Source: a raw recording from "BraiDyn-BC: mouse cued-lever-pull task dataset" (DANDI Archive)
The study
Water-restricted, head-fixed mice learned over 15 sessions to pull a lever with the right forelimb within 1 s of a tone and hold it for water, while the dorsal cortex was imaged through the intact skull. The collection (25 mice) was made to relate cortex-wide activity to movement and to behavioural change during learning.

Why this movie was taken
One training session, day 12, of an awake female VGluT1-Cre::Ai162 mouse (GCaMP6s in excitatory neurons; population calcium, not single cells). Left: blue-excited fluorescence. Right: blue minus violet dF/F against each pixel's 25th percentile in the clip, -5.7% (black) to +21.9% (white); some blood-flow signal remains on vessels. Olfactory bulbs top, visual cortex bottom, left hemisphere left; possibly rotated or mirrored. About 0.3 s per frame (9 raw frames averaged), 0-59.4 s; scale not recorded. Tones (0.2 s): 3.9, 31.7, 53.5 s (successful pulls), 24.9 s (missed). Water: 4.1, 32.5, 54.2 s. Pulls start at 4.0, 5.7, 8.9, 12.3, 16.4, 20.4, 28.0, 32.4, 37.4, 40.7, 45.1, 49.1, 54.1, 56.3 s, mostly without a tone; licking accompanies most. Body movement is known only as 2 s means.

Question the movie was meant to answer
Does cortical activity change around tones, pulls, licking, water or body movement, and if so where and when?

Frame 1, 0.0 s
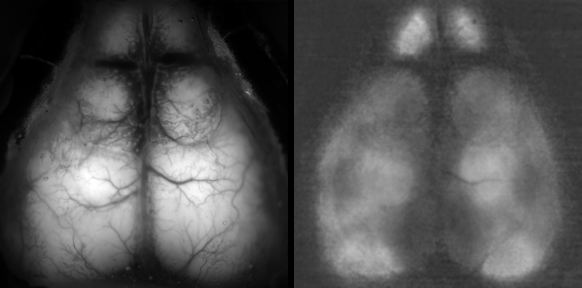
The excitatory neurons across this awake mouse's dorsal cortex carry GCaMP6s, so dF/F reports pooled calcium from many cell bodies and their processes, lagging spiking by a few hundred milliseconds or more. Behind the olfactory bulbs lie the frontal and motor areas, which in other work help plan and drive limb and tongue movements; then the somatosensory areas for limbs, whiskers and face, with retrosplenial cortex along the midline and visual cortex at the back. Long-range axons, including callosal ones, link these areas and the two hemispheres. The experiment asks how this network changes around tones, pulls, licking and water on training day 12.

Now, almost 4 s before the first tone and listed pull, the cortex is active but unevenly so. Signal is highest in both bulbs, perhaps reflecting sniffing, and is also raised in paired parietal patches, probably limb somatosensory cortex, and in posterior visual cortex. Frontal cortex is intermediate, while retrosplenial cortex and a lateral patch, possibly whisker cortex, are lower. The near mirror symmetry suggests a shared bilateral state, such as arousal or ongoing body movement, but one frame cannot identify its cause. The dark line crossing the right parietal patch follows a vessel, so there it reflects blood rather than neurons.

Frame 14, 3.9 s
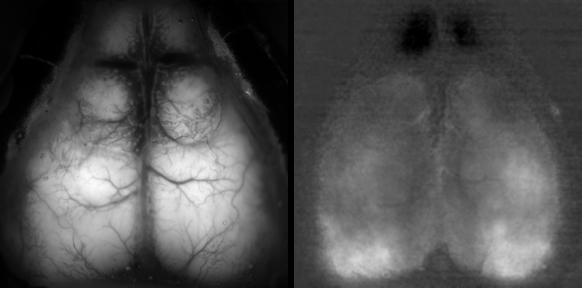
The cortex reorganises before the first tone, so much of this change is ongoing activity rather than a response to the cue. Frontal and motor areas fall first, within about 0.6 s, while the parietal limb patches, visual cortex and both bulbs stay active until about 1.8 s, then fade. The load sensor averages 2.3 times the session mean for the first 2 s and only 0.3 for the next two, with no pull or lick, so this early pattern probably reflects body movement and its end. The bulbs switch from high to below baseline between 1.8 and 2.7 s and stay low. That abrupt paired drop suggests reduced mitral and tufted cell activity, perhaps from slower sniffing as the mouse settles, though imperfect blood-flow correction could deepen it.

From 3.3 s, activity rises in right visual and lateral cortex, probably including whisker cortex, and by 3.9 s visual cortex is strong on both sides. Frontal cortex recovers only slightly. Body movement is low on average here, so whisking or rising arousal is likelier than a large posture change, though a brief movement could hide in the 2 s mean. The last frame averages about 0.3 s from tone onset, so it probably already includes the start of the pull at 4.0 s and cannot separate the two. Midline vessels turn from dark to pale, which reflects blood or slight motion.

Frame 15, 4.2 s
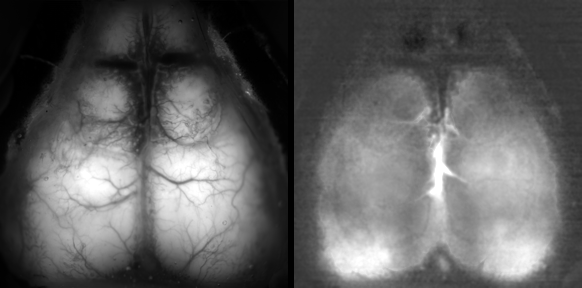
Excitatory activity spreads across most of the dorsal cortex as the mouse pulls, licks and receives water. Frontal and motor areas, which had barely recovered before the tone, rise by about 3 to 4% dF/F on both sides, while the parietal limb areas rise more, about 9% on the right and 6% on the left. Visual cortex, already active, climbs by a similar 6%. The medial strips beside the midline, probably retrosplenial cortex, gain 4 to 5%, and the probable whisker areas gain least. Pull commands, limb sensation, the tone and the start of licking could all contribute, and they fall too close together to separate with 0.3 s averages and slow GCaMP6s. The response is bilateral and strongest on the same side as the pulling forelimb, so it is not simply contralateral forelimb drive; whole-body movement or arousal probably recruits both sides, and the load sensor rises to about twice the session mean.

The strongest change follows the superior sagittal sinus and the veins joining it, so it is blood or brain motion, not neurons; straining during the pull may shift venous volume. Some of the diffuse rise could share that cause. The bulbs recover part of their deficit.

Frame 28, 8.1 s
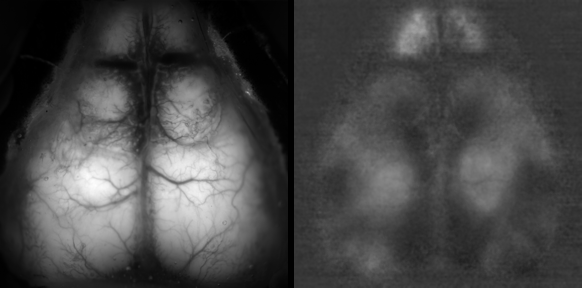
The broad activation around the first pull narrows into the paired parietal patches, probably limb somatosensory cortex, then fades. The right patch leads at 4.8 s, the two are similar by 5.4 s, and the left is stronger at 6.0 s, just after the untoned pull at 5.7 s. Because the stronger side switches between two pulls by the same forelimb, a fixed contralateral limb response cannot explain it; the other limbs, posture or licking probably contribute. The left patch was also rising before the second pull.

Visual cortex decays from about 5 s and is near or below baseline by 6.9 s, while limb areas remain raised at 8.1 s, about 0.9 s after the lever is released, perhaps through continued limb input. Medial frontal cortex falls below its surroundings. The sinus signal stays high while the mouse licks, even between the two pulls when the lever is free, and drops between 7.2 and 7.8 s, as licking ends at 7.0 s and the lever is released at 7.2 s. It therefore follows the licking and pulling bout rather than the cortical decay, making a shared vascular cause for the diffuse rise less likely.

Both bulbs rise sharply between 7.5 and 8.1 s, perhaps with renewed sniffing, as cortex quietens.

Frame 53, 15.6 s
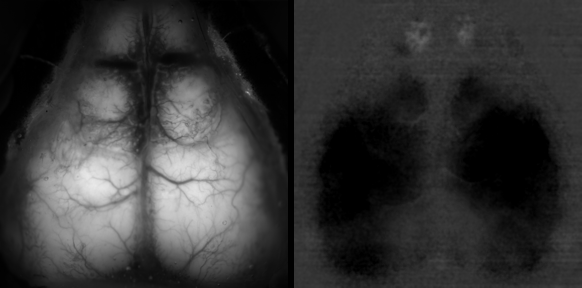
The mouse's cortex alternates between a movement-linked state and a quiet one. By 9.3 s, after the 8.9 s pull, limb somatosensory and frontal areas are raised on both sides, then fade by about 11 s. The next change begins in retrosplenial cortex, which rises from 11.4 s and is strongly active by 11.7 s, well before the 12.3 s pull and before licking starts at 12.0 s. Limb and lateral somatosensory cortex meanwhile fall below baseline, and parts of lateral visual cortex briefly join the retrosplenial rise. The sinus stays darker than the strips beside it, so this early signal is probably neuronal. By 13.2 s frontal, limb and visual areas are active again, with the probable whisker patch left out. The sinus and its veins brighten around both pulls, more at 8.9 s than at 12.3 s, but the cortical rise peaks after they have faded.

The activity is gone by 14.4 s, and by 15.6 s lateral sensorimotor cortex is deeply suppressed on both sides while retrosplenial cortex stays near baseline. A pause in movement, with less limb and whisker input, probably explains this, as body movement averages only 0.2 of the session mean, though delayed blood flow could deepen it. The bulbs peak near 14 s with cortex already low, so they follow a separate drive, perhaps sniffing.

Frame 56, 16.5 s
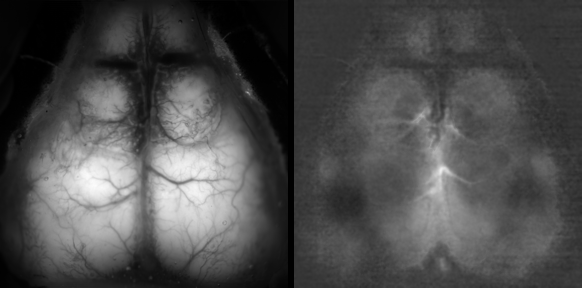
Retrosplenial cortex activates first, while lateral sensorimotor cortex is still suppressed; the wider cortex joins around the untoned pull at 16.4 s. By 15.9 s excitatory activity jumps in both retrosplenial areas and extends forward beside the midline. The sinus between them stays darker, so this is probably neuronal rather than venous. By 16.2 s the retrosplenial signal is weakening and the lateral suppression is lifting. A similar retrosplenial rise with low limb cortex came before the 12.3 s pull, but not the toned one, so it may mark a quiet internal state or its ending rather than a fixed pull command.

At 16.5 s frontal, limb and visual cortex rise above their suppressed level on both sides within one frame, probably through movement, sensory input and arousal together. The probable whisker patches stay lowest, as at 13.2 s, which argues against a uniform artefact. The sinus and its veins brighten at the same moment, so blood or brain motion may add to the diffuse rise. The bulbs sit near baseline before the pull and rise only slightly with it.

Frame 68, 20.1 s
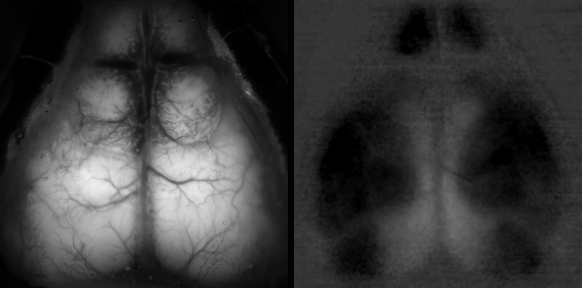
The pull-related activation gives way to quiet, and then retrosplenial cortex rises again. By 17.1 s frontal, limb and lateral face areas are strongly active, while the sinus signal has vanished, so this peak is mainly neuronal. The response then narrows to an anterolateral band from frontal to probable mouth cortex, plus the right limb patch. The last lick contact and the lever release both come at 16.9 s, yet the band is still raised at 17.7 s, so slow GCaMP6s decay or mouth and face movement without spout contact must carry it; this untoned pull earned no water, so reward consumption cannot.

The cortical activity is gone by 18.3 s. Paired medial frontal patches, probably secondary motor cortex, rise at 18.9 s while limb cortex stays low, then fade as lateral suppression deepens at 19.5 s. At 20.1 s retrosplenial cortex and the strips in front of it rise, just before the 20.4 s pull. This third such sequence strengthens the link to untoned pulls following quiet, but does not show that it triggers them.

The bulbs outlast the cortical response, then fall sharply after 18.9 s, in a period when body movement averages only 0.1 of the session mean. At 15.6 s they were near baseline during similar cortical suppression, which again suggests partly separate control.

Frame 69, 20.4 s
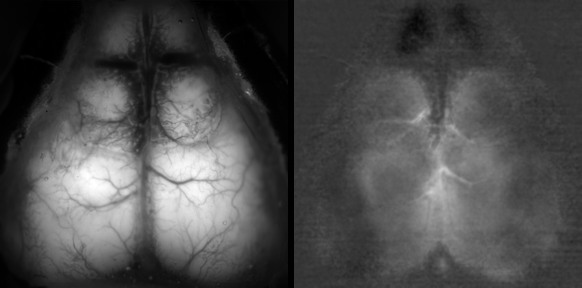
Lateral sensorimotor cortex escapes its suppression within a single frame as the untoned pull begins at 20.4 s. Frontal and limb areas climb from well below baseline to modestly above it on both sides, while retrosplenial cortex, already active at 20.1 s, stays raised. This is the third time the order has run from retrosplenial to widespread cortex around an untoned pull. Motor output, returning limb input and an arousal shift probably act together, and 0.3 s averages cannot show which leads. The left limb patch remains dimmer at its centre than around its edge, so its core is not yet strongly recruited.

The sharpest brightening follows the sinus and its tributary veins, as at 4.2 and 16.5 s. Blood or brain motion at pull onset therefore probably inflates the midline signal, and how much retrosplenial neurons themselves gained is uncertain. The bulbs recover slightly but stay below baseline, so the widespread rise again largely spares them.

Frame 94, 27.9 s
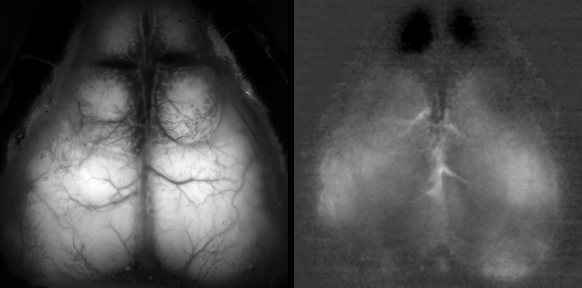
After the 20.4 s pull, excitatory activity concentrates in limb somatosensory cortex, then shifts backward into a movement state without any pull. Both limb patches are intense at 21.6 s with frontal cortex moderately active, but by 24.0 s visual and posterior lateral areas lead, limb cortex is still high and frontal cortex is at baseline. The lever and spout have been untouched since 21.4 s, yet the load sensor reads three times the session mean from 22 to 24 s, the clip's highest. Body movement with its sensory input and arousal therefore probably drives this pattern, which is accompanied by high bulbs and no bright sinus.

The missed tone at 24.9 s finds frontal cortex quiet and posterior activity already falling. At 25.5 s frontal cortex is still low, so no pull-like activation is visible, though a brief response could be missed.

By 26.7 s the probable left whisker area is active, and by about 27.3 s both are, perhaps through whisking, while body movement averages only 0.1. These areas usually stayed low around earlier pulls. Retrosplenial cortex is low at 26.7 to 27.6 s, and the midline brightening at 27.9 s follows the sinus, so the retrosplenial-first sequence is not evident before this untoned pull.

The bulbs are high from 21.6 to about 25.8 s, then collapse by 26.7 s, as movement stops and again ahead of a pull.

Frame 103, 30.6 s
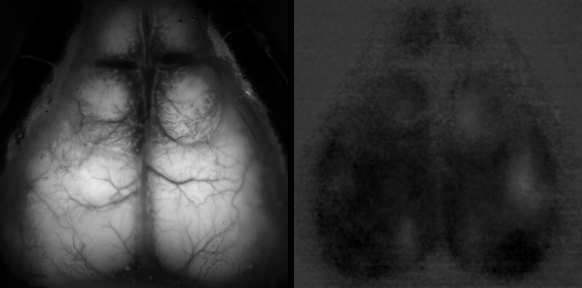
The untoned pull at 28.0 s recruits most of the dorsal cortex, and the network then drops into broad suppression. By 28.2 s limb, frontal and visual areas are up on both sides, with right limb and visual cortex strongest. By 28.8 s the sinus signal has gone while both limb patches and lateral sensory cortex stay intense, so this peak is mainly neuronal. The whisker areas, active before the pull, remain so, unlike at 13.2 and 16.5 s; whisking together with limb input probably explains this.

Retrosplenial and medial frontal cortex fall first, while limb, lateral face and visual areas persist to 29.7 s. By 30.6 s most cortex is below baseline, apart from a right lateral patch, probably whisker cortex. Right visual cortex swings from among the most active areas to the lowest, so delayed blood flow may deepen its undershoot. Retrosplenial cortex is now low too, unlike in the quiet at 15.6 s, so quiet states differ.

The bulbs recover after the pull, peak near 29.4 s, then fall alongside cortex.

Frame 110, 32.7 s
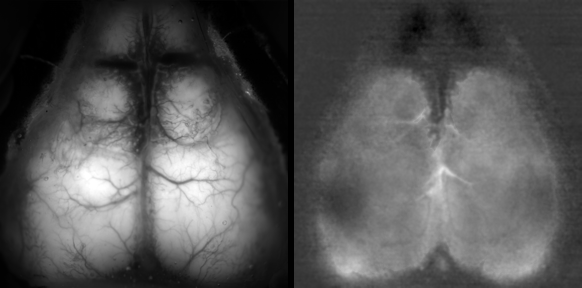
Retrosplenial cortex again activates before a pull, this time a rewarded, toned one, so the earlier link to untoned pulls was too narrow. Frontal cortex starts to recover at 30.9 s, with paired anterolateral patches by 31.2 s, perhaps mouth-related motor cortex. Retrosplenial cortex is already rising by then, before the 31.7 s tone, so the tone did not start it, though it may add to the stronger signal at 31.8 s.

The 0.7 s between tone and pull helps separate the two. At 31.8 and 32.1 s limb and lateral cortex stay deeply suppressed, so the tone alone brings no prompt widespread response. Frontal and visual areas jump at 32.4 s, as the pull begins, and limb cortex joins fully by 32.7 s, after water. Movement, sensory return and arousal probably drive this, although GCaMP6s lag leaves room for a delayed cue effect. The left whisker patch lags and posterior visual cortex is strongest. The sinus brightens most at 32.7 s, after the cortical rise began; the bulbs stay low.

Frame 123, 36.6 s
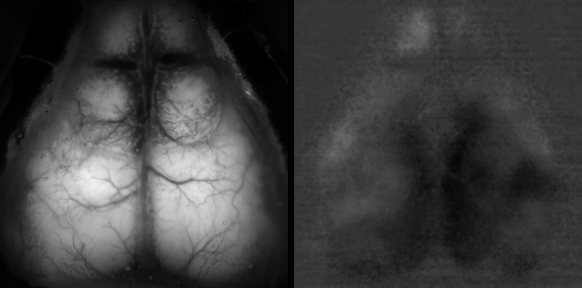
The rewarded pull gives way to a long period of limb somatosensory activity, lasting about 3 s after water, while the mouse keeps the lever pulled from 32.4 to 35.2 s and licks until 35.1 s. At 33.3 s limb, frontal and visual areas are all strong, with the brightest focus in the right limb patch and the probable whisker patches and medial frontal spots left out. Visual cortex drops to or below baseline by 34.8 s, but both limb patches stay intense to 35.4 s, now matched, and fade by 36.0 s. The limb response thus holds for as long as the lever does and decays on release, so sustained limb posture and input probably maintain it, with licking a possible contributor. The shift from right dominance happens within this single hold, so it does not require a second pull.

The sinus also stays bright through 35.1 s and vanishes by 35.4 s, as the hold and licking end together, while limb cortex is barely reduced; the limb signal that outlasts it is mainly neuronal. The first rewarded bout showed the same match, and the brief flares at 16.4 and 28.0 s went with pulls and licks of about 0.5 s. Straining or mouth movement may therefore shift venous volume, with no need for a special effect of reward.

By 36.6 s medial cortex, including retrosplenial, and the right whisker area are suppressed. The bulbs recover by 33.3 s; later the left rises more.

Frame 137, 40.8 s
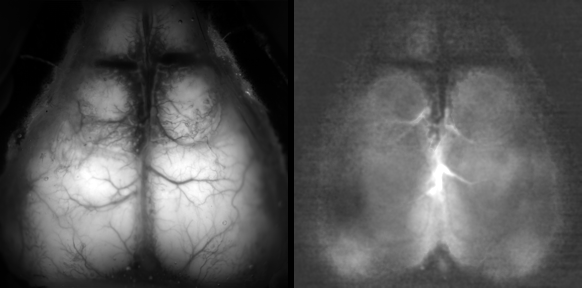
The cortex goes through two more quiet-to-active cycles around untoned pulls at 37.4 and 40.7 s. At 37.2 s limb cortex is suppressed, most deeply on the right, while retrosplenial cortex has only recovered to baseline. By 38.1 s both limb patches and the frontal-to-probable-mouth band are strongly active without a bright sinus, so this is mainly neuronal, probably movement, limb input and licking. Medial areas fall first, and by 39.3 s suppression is broad, deepest in the left whisker area. The response ends sooner than after the last water reward, but this pull lasted 0.4 s against 2.8 s, so lever holding and drinking cannot be told apart.

Retrosplenial cortex flickers up at 39.6 s and fades. At 40.2 s medial frontal strips, paired lateral visual patches and the right whisker area rise while limb cortex is low. At 40.5 s retrosplenial cortex jumps by about 9% on both sides, with the sinus darker between and limb cortex still suppressed. This average may include the start of the 40.7 s pull, but retrosplenial cortex clearly precedes limb cortex, within a wider medial, visual and whisker pattern. By 40.8 s activity is widespread, though the sinus flare inflates the midline. The bulbs slip to about baseline before both pulls.

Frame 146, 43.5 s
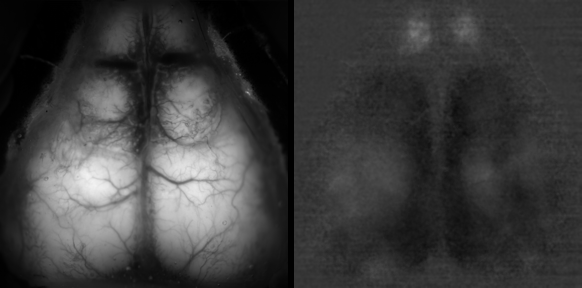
The untoned pull's widespread activation concentrates in limb somatosensory cortex, then fades from medial areas outward. By 41.4 s both limb patches, the lateral frontal band and visual cortex are strongly active; the right limb patch keeps climbing to about 42.0 s while the left has already levelled off. The sinus signal is gone by 41.7 s, so this late limb peak is mainly neuronal. The lever was released and licking ended at 41.4 s, so holding the lever cannot sustain it; returning limb input, a posture shift and slow GCaMP6s decay are likelier.

Frontal cortex falls by 42.6 s while visual cortex persists, then drops by 43.2 s. Faint limb activity remains at 43.5 s, about 2 s after release of an unrewarded pull, so water is not needed for a lingering response, although the intense phase is shorter than with the last, long-held rewarded pull. Medial frontal and retrosplenial cortex are now suppressed. The right whisker area, raised before the pull, sinks deeply by 43.2 s and then partly recovers, perhaps as whisking changes. The bulbs peak near 42.0 to 42.6 s and outlast most of the cortical response.

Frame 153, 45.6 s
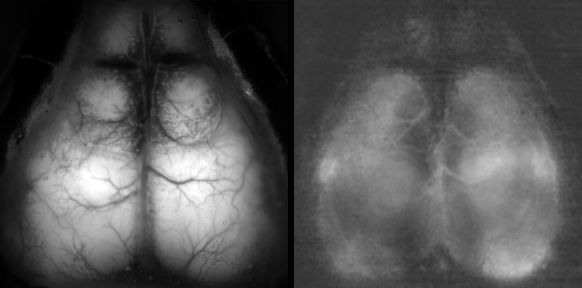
The cortex drops into one of its deepest quiet states of the clip, then reactivates around the untoned pull at 45.1 s. The last limb activity is gone by 44.1 s, and suppression takes in retrosplenial and visual cortex too, unlike the quiet at 15.6 s. Lost movement-related input and low arousal probably contribute, with delayed blood flow perhaps deepening it. Small paired lateral visual patches are the first to lift, at 44.4 s, and medial frontal cortex follows at 44.7 s.

By 45.0 s retrosplenial cortex is raised while lateral sensorimotor cortex stays low. The signal spreads beyond the flaring sinus and veins, so it is probably partly neuronal, but this average may include pull onset, so a true lead is uncertain. Frontal, limb and visual cortex join by 45.3 s; at 45.6 s right limb and right visual cortex lead, with paired far-lateral spots, perhaps face or secondary somatosensory cortex, as the venous signal fades. The probable whisker areas lag, most clearly on the left.

The bulbs slip only slightly below baseline before this pull, between 44.4 and 45.0 s, far less than before the 28.0 s pull, then recover.

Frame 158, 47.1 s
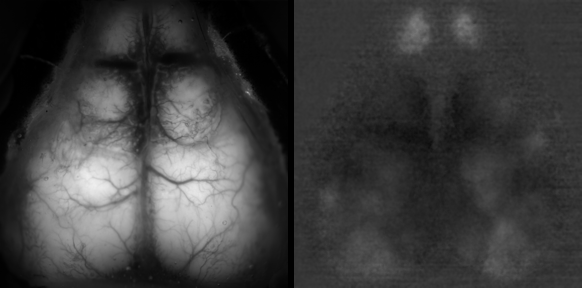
The cortex reaches the peak of its response to the untoned pull and then shuts down within about 1 s. At 45.9 to 46.2 s the limb, lateral frontal and far-lateral areas, the last perhaps face or secondary somatosensory cortex, are strongly active on both sides. The right limb and right visual areas lead, while the sinus and vein signal has largely gone, so this peak is mainly neuronal, probably limb and face input with movement.

By 46.5 s activity drops across the cortex, and medial frontal areas are below baseline by 46.8 s while both limb patches, visual cortex and a right far-lateral spot linger. Limb signal halves in about 0.4 s, close to the fastest mean half-decay reported for GCaMP6s in transgenic cortex, 0.36 to 0.65 s [PMC4177405], so spiking probably stopped abruptly, perhaps as movement ended; delayed blood flow may deepen the suppression that is broad by 47.1 s. Lever release and licking end by 45.7 s. The response ends sooner than after the 40.7 s pull, although neither earned water, so reward does not set its length.

The bulbs rise from 45.9 s, peak at 46.5 s, slightly after cortex, and lose more than half of that by 47.1 s. They trail the cortical shutdown, perhaps with sniffing.

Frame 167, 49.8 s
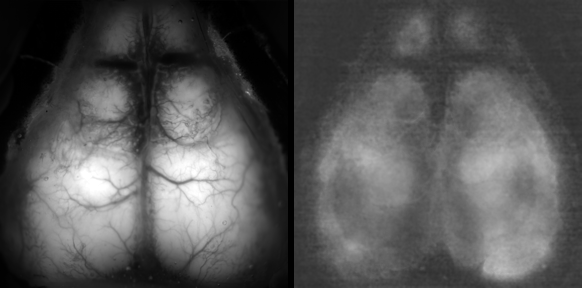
The medial cortex leads again before the untoned pull at 49.1 s, this time more clearly than before the 45.1 s pull. At 47.4 s medial frontal and retrosplenial cortex are among the most suppressed areas. By 48.0 s medial frontal patches are lifting, and by 48.6 s a continuous medial strip through retrosplenial cortex is active, while lateral sensorimotor cortex and paired posterior visual patches sink well below baseline. The veins have barely brightened by then, so this lead is probably neuronal. The opposed medial and lateral changes suggest a shift in network state, perhaps in arousal or preparation, rather than a uniform rise.

Frontal, limb and visual areas are widely active by 49.2 s, as the venous flare peaks. By 49.8 s the flare has gone, yet both limb patches and right visual cortex are strong, so this later response is mainly neuronal. The probable whisker areas lag.

The bulbs dip moderately below baseline from 48.0 to 48.9 s, before the pull, and recover by 49.8 s, perhaps with sniffing.

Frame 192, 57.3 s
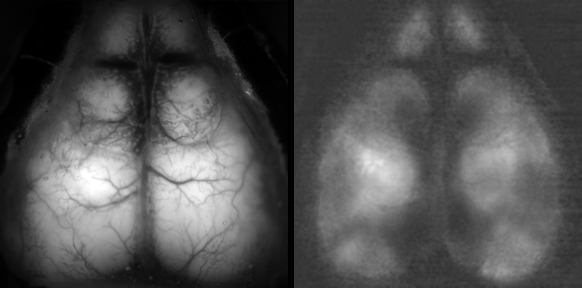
Limb somatosensory cortex stays active after the untoned 49.1 s pull, then drives up again around the rewarded pull at 54.1 s. By 51.0 s frontal and medial areas have dropped out while both limb patches and visual cortex remain strong, and they are still raised at 52.2 s. The lever and spout were last touched at 49.5 s, but body movement averages 2.4 times the session mean from 50 to 52 s, so this is probably a separate movement bout, like that at 22 to 24 s, rather than a long pull response. As movement falls to 0.3 the activity fades and the bulbs collapse.

The tone at 53.5 s leads the pull by 0.6 s. At 53.4 s retrosplenial cortex is the most suppressed cortical region, and at 53.7 s it still is, with limb cortex low and no widespread rise, so the tone again evokes little before the pull. Retrosplenial cortex rises only at 54.0 s, together with the sinus, in a frame that probably includes pull onset, so no lead is seen here.

By 54.9 s, after water, activity is widespread, with the right limb patch brightest and a sinus flare inflating the midline. The flare lasts through 55.8 s although the lever was freed at 55.0 s, as licking continues; it dips at 56.1 s and returns with the 56.3 s pull. Both limb patches stay intense, so this is mainly neuronal. The left patch leads on average from 55.2 to 55.5 s, before that pull, and dominates by 57.3 s as the right fades, probably as limb use or posture shifts.

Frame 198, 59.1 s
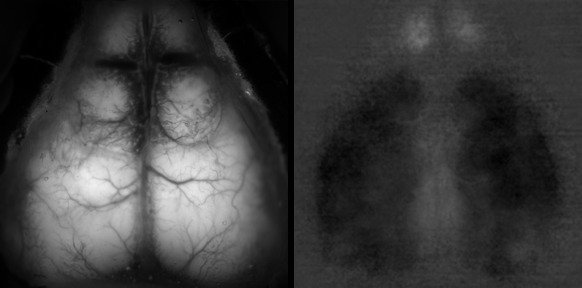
The cortex leaves the movement-linked state and enters a quiet one in which medial areas switch on as lateral areas shut down. Frontal activity is nearly gone by 57.9 s, while both limb patches shrink to weak cores by 58.2 s, along with a right lateral band, perhaps face cortex. Limb and mouth input is probably ending as the mouse settles after the 56.3 s pull.

Retrosplenial cortex is the most suppressed region at 57.9 to 58.2 s, yet within one frame at 58.8 s it rises on both sides, together with the medial strip in front of it. The sinus between is slightly darker, so this is probably neuronal. By 59.1 s the strip is already weakening, and lateral sensorimotor cortex falls deeply on both sides.

This pattern resembles the lead before several pulls, but none is listed before the clip ends at 59.4 s. It may therefore belong to the quiet state itself rather than to pull preparation, though a later pull cannot be excluded. The bulbs fade gradually but stay raised, without their usual pre-pull collapse.

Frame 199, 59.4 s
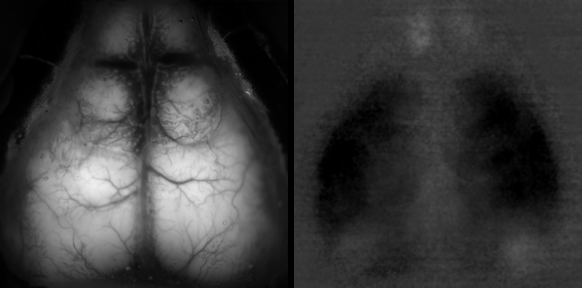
The cortex sinks further into its quiet state, but visual areas begin to part from the rest. Lateral sensorimotor cortex, including the probable whisker areas and the lateral frontal band, falls deeper below baseline on both sides, consistent with little movement-related limb, face and whisker input. The retrosplenial rise of 58.8 s keeps fading towards baseline, so here it was a brief event within quiet, with no widespread activation visible by the end of the clip.

Meanwhile, paired patches in posterior visual cortex rise, the right more than the left. Suppression deepens just in front of them, so this is not a uniform recovery or artefact. Similar lateral visual patches rose before the 40.7 and 45.1 s pulls, so they may mark a changing internal state or arousal, though the clip ends too soon to show whether movement follows. The bulbs dim again, the right more than the left, and stay only slightly raised.

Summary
Excitatory neurons across this mouse's dorsal cortex switch between quiet and widely active states, which GCaMP6s reports as pooled, slowed calcium. In quiet periods, lateral sensorimotor cortex sinks below baseline (15.6, 30.6, 44.1, 59.4 s), probably as limb, face and whisker input falls. Retrosplenial or other medial cortex often rises while lateral cortex is still low (11.7, 15.9, 20.1, 31.5, 40.5, 48.6 s). Around pull onset, frontal, limb and visual areas rise together on both sides within about 0.3-0.6 s (4.2, 16.5, 20.4, 32.4, 45.3 s), probably through movement, sensory return and arousal acting together. The later response concentrates in limb somatosensory cortex, ending within about 1-2 s of short pulls (17.1-18.3, 45.9-47.1 s) or lasting through a long lever hold (32.7-35.4 s). A second active state comes with body movement and no pull or lick (0-1.8, 22-24.6, 50-52 s): limb and visual cortex and the bulbs are high while frontal cortex is at or near baseline. A sinus and vein flare follows licking and pulling bouts, so it is not a neuronal signal. The clip ends in quiet.

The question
Largely yes for pulls and body movement. Cortical activity changes around pulls, toned or not, with bilateral frontal, limb and visual activation (4.2, 16.5, 20.4, 28.2, 32.4, 45.3, 49.2 s). Body movement can be partly separated from pulling: in the 13 two-second bins without pulls or licks, limb and visual signal rises with the load sensor (correlations about 0.85), whereas frontal cortex exceeds about 3% dF/F mainly around pulls. The tone alone produced no visible widespread response: lateral cortex stayed suppressed at 31.8-32.1 s, limb and retrosplenial cortex were low at 53.7 s, and no pull-like activation followed the missed tone at 24.9 s. So few trials cannot exclude small or brief responses. Water has no separable effect: the long limb response at 33.3-35.4 s coincides with both drinking and a 2.8 s lever hold. Licking cannot be separated from pulling at onset, because it accompanies nearly every pull. Venous signal makes midline onset amplitudes uncertain.

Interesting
1. Medial cortex, often retrosplenial, rises during lateral suppression before several pulls (11.7, 15.9, 20.1, 31.5, 40.5, 48.6 s), yet not before 28.0, 37.4 or 54.1 s, and it also rises at 58.8 s with no listed pull by the clip's end. It may mark an internal state that favours movement rather than a command. I am fairly sure of the pattern, less of its meaning. Test: align many sessions to medial rises and pulls with pupil and video, then silence retrosplenial cortex optogenetically.

2. The bulbs are high during body movement (0-1.8, 22-25, 50-52 s) and drop when the mouse becomes still, often ahead of a pull (2.7, 19.2-20.1, 26.7, 52.8 s). A fall in sniffing with stillness may explain this better than pull preparation, though they also peak near 14 s with little movement. Confidence is moderate for the movement link, low for the cause. Test: record respiration, with electrodes in the bulb.

3. The stronger limb patch switches sides during task bouts by the same forelimb (right at 4.8 s, left at 6.0 s; right at 54.9 s, left from about 55.5 s, before the next pull). Posture or the other limbs may contribute. I am fairly sure of the switch, unsure of the cause. Test: track all four limbs at high speed and regress each hemisphere's activity on them.

